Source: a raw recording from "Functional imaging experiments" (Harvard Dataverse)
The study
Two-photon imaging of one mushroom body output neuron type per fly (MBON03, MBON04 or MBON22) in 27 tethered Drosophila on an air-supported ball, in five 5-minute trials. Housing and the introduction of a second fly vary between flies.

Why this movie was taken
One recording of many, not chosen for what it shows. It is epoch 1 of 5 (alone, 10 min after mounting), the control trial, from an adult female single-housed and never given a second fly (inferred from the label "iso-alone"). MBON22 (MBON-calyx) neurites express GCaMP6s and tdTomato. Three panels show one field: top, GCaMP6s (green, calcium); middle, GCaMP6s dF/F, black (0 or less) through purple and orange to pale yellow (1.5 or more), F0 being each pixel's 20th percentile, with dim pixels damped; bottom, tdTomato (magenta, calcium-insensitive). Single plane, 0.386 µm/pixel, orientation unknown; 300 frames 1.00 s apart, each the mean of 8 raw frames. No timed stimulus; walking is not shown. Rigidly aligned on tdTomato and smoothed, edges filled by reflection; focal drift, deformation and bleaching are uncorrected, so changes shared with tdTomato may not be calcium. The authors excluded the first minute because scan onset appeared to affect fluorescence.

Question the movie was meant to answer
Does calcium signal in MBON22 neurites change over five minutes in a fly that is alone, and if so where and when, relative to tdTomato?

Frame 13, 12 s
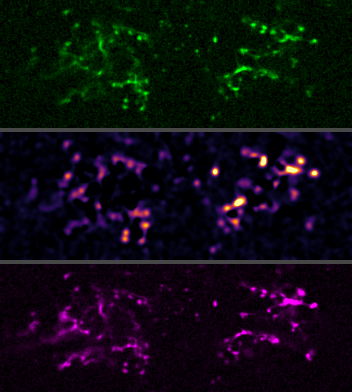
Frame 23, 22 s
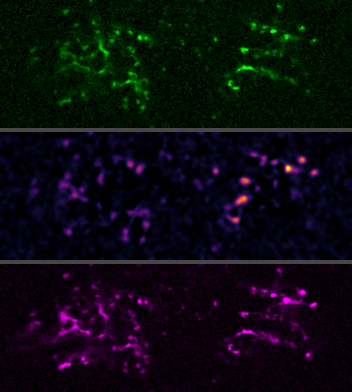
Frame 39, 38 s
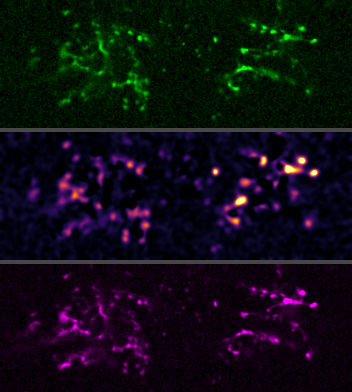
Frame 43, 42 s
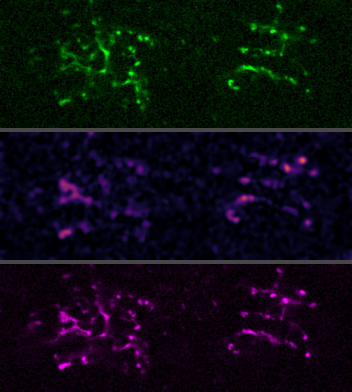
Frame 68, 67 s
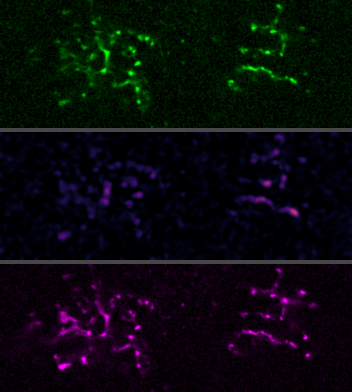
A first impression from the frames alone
Outer branches of both groups switch together between low and high calcium with no timed stimulus. Seen: GCaMP6s in the outer branches of both groups is high near 72-76, 137-146, 222-223 and 270 s. It is low near 111-128, 171-183, 250-257 and 291 s, while tdTomato in the outermost beads stays nearly steady. The earlier measurements give about a threefold range, a correlation near 0.9 and no lag above one second. Inference: shared synaptic input, coupling between the groups or a change of fly state drives slow bouts in a lone fly. Such bouts would make a five-minute mean a poor social-free baseline.

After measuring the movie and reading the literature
Outer nerve branches pulse together, inner ones do not
In one fly left alone, the outer labelled nerve branches on both sides of the brain rose and fell in calcium together in all 37 changes counted over four recordings, while the neighbouring inner branches did not follow; a fifth recording hardly changed, and a link to brain stillness is suggested but not proven.

First, what could not be run or came out against the reading. No second fly, no calcium-insensitive green control and no ball speed were available, so everything below concerns one fly. A second movement measure, lateral displacement of the inner branches, showed no relation to the outer calcium, and the held-out first minute was inconsistent.

The firm part is the calcium itself. The outermost branches and beads of both groups rise and fall about 2.3-fold over tens of seconds, and the two sides agree (r = 0.97). All 37 transitions counted in epochs 1-4 went the same way on both sides and the inner branches followed in none; in epoch 5, with almost no bouts, 9 of 13 agreed and the inner branches followed in 4. Correlations stay high in every epoch (0.88-0.98).

Could processing have made this? The movie is a single plane, each frame the mean of 8 raw frames, aligned and smoothed. Averaging and smoothing hide events under a second and could blur lags, but cannot raise green without tdTomato in one set of branches and not in its neighbours. Moving out of the plane can change brightness, and does dominate this movie. It cannot account for beads with flat tdTomato or the 2.2-fold contrast between tdTomato-matched frames, although tdTomato patterns explain 19-45% of the outer ratio.

The reader's list needs trimming: the thick right branch is not part of it and right-hand tdTomato is not steady.

Why it happens is open. Synchrony needs no coupling, since one MBON22 cell is described as reaching both crepines. The outer set has a four-fold lower mean GCaMP/tdTomato with a step of a few pixels, which suggests a different cell but does not show it. A change of fly state is suggested: tdTomato in inner pixels changes less during high bouts than in adjacent low ones in 35 of 37 pairs in epochs 1-4, though 8 of 13 in epoch 5 and with time-shift fractions from <0.005 to 0.075 in epochs 1-4. Unsmoothed and focus-corrected, only epochs 1 and 3 pass.

Movement-related calcium across the fly brain is known (Aimon et al., PMC10168698). What is left as new is the split between two neurite sets in this MBON22 recording. The source paper was not found, so it may already show this.

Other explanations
(a) Focus or alignment artefact: 5%. For: focus dominates the movie and explains part of the ratio variance. Against: plane-matched contrast, flat-tdTomato beads, unmoved inner set.
(b) Who is synchronous. A bilaterally projecting cell on each side: 60%; two cells with shared input or coupling only: 40%. For the first: one MB-CP1 (MBON22) cell has terminals in both crepines. Lags under 1 s are not resolved, so the data do not separate them.
(c) One neuron with active outer and silent inner compartments: 30%. Against: mean GCaMP/tdTomato steps from about 0.4 to about 1.3 within a few pixels. For: inner GCaMP could be near its ceiling, and the driver is nominally one type. Not testable here.
(d) The jitter relation is a focus or noise by-product: 25%. For: lateral displacement and the held-out minute do not support it, background-noise change correlates 0.19 in epoch 2. Against: inner ratio near zero in epochs 1-4 and 35 of 37 adjacent pairs.
(e) Loss of bouts at 1-2 h: tissue rundown or a change of state, not separable. The outer/inner ratio does not fall (medians 0.25, 0.19, 0.16, 0.26, 0.30).

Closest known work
Nearest: PMC10168698 (passages opened), Aimon et al. 2023. Same: calcium in a tethered fly follows spontaneous movement bouts, with bilateral components; some serotonergic activity is inhibited during walking. Differs: whole-brain imaging, mostly increases with walking, and walking was measured. Left as new: two neurite sets in one MBON22-line image, one with slow bilateral bouts and one flat, in one fly.
PMC4273437 (passages opened): MB-CP1 anatomy, one cell per hemisphere, terminals in both crepines; explains synchrony, no physiology.
PMC4273436 (passages opened): MBON activation and sleep; MBON-calyx is mentioned with sleep-promoting drivers but the MB242A effect was not replicated. Lead only.
PMC7909955 (passages opened): MBON22 among inputs of MBON24; no activity.
PMC10945696 (passages opened): driver lines; nothing on this.
PMC10225628 (abstract only): larval calyx MBONs and odour intensity.
PMC7606933 (abstract only): bumblebee mushroom body extrinsic neurons correlate with behavioural state.

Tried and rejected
Focus only: rejected by matching and partial correlation. Clipped tdTomato: rejected with shoulder pixels. Strict two-state switching: not supported; histograms broad. Rhythm: weak autocorrelation peaks (0.24 and 0.27 at 42 and 82 s, epoch 3; none in epoch 1). Scoring each bout's mean jitter against the epoch median gave high bouts stiller in 13 of 26 and low bouts more moving in 25 of 27; jitter is skewed, which biases both counts, so adjacent bouts were compared instead. Timing: falls coincided with above-median jitter in 13 of 19 and rises with below-median jitter in 3 of 18 in epochs 1-4, so jitter is not simply low at rises; order is unresolved. Lag curves peak at or up to 6 s before the jitter. Poor five-minute baseline: whole-mask green varies 6.6-8.4% and the outer set gives 11-16% of it in epochs 1-3, so not supported for a whole mask; the authors' masks were not seen. The jitter measure was found by looking, not planned.

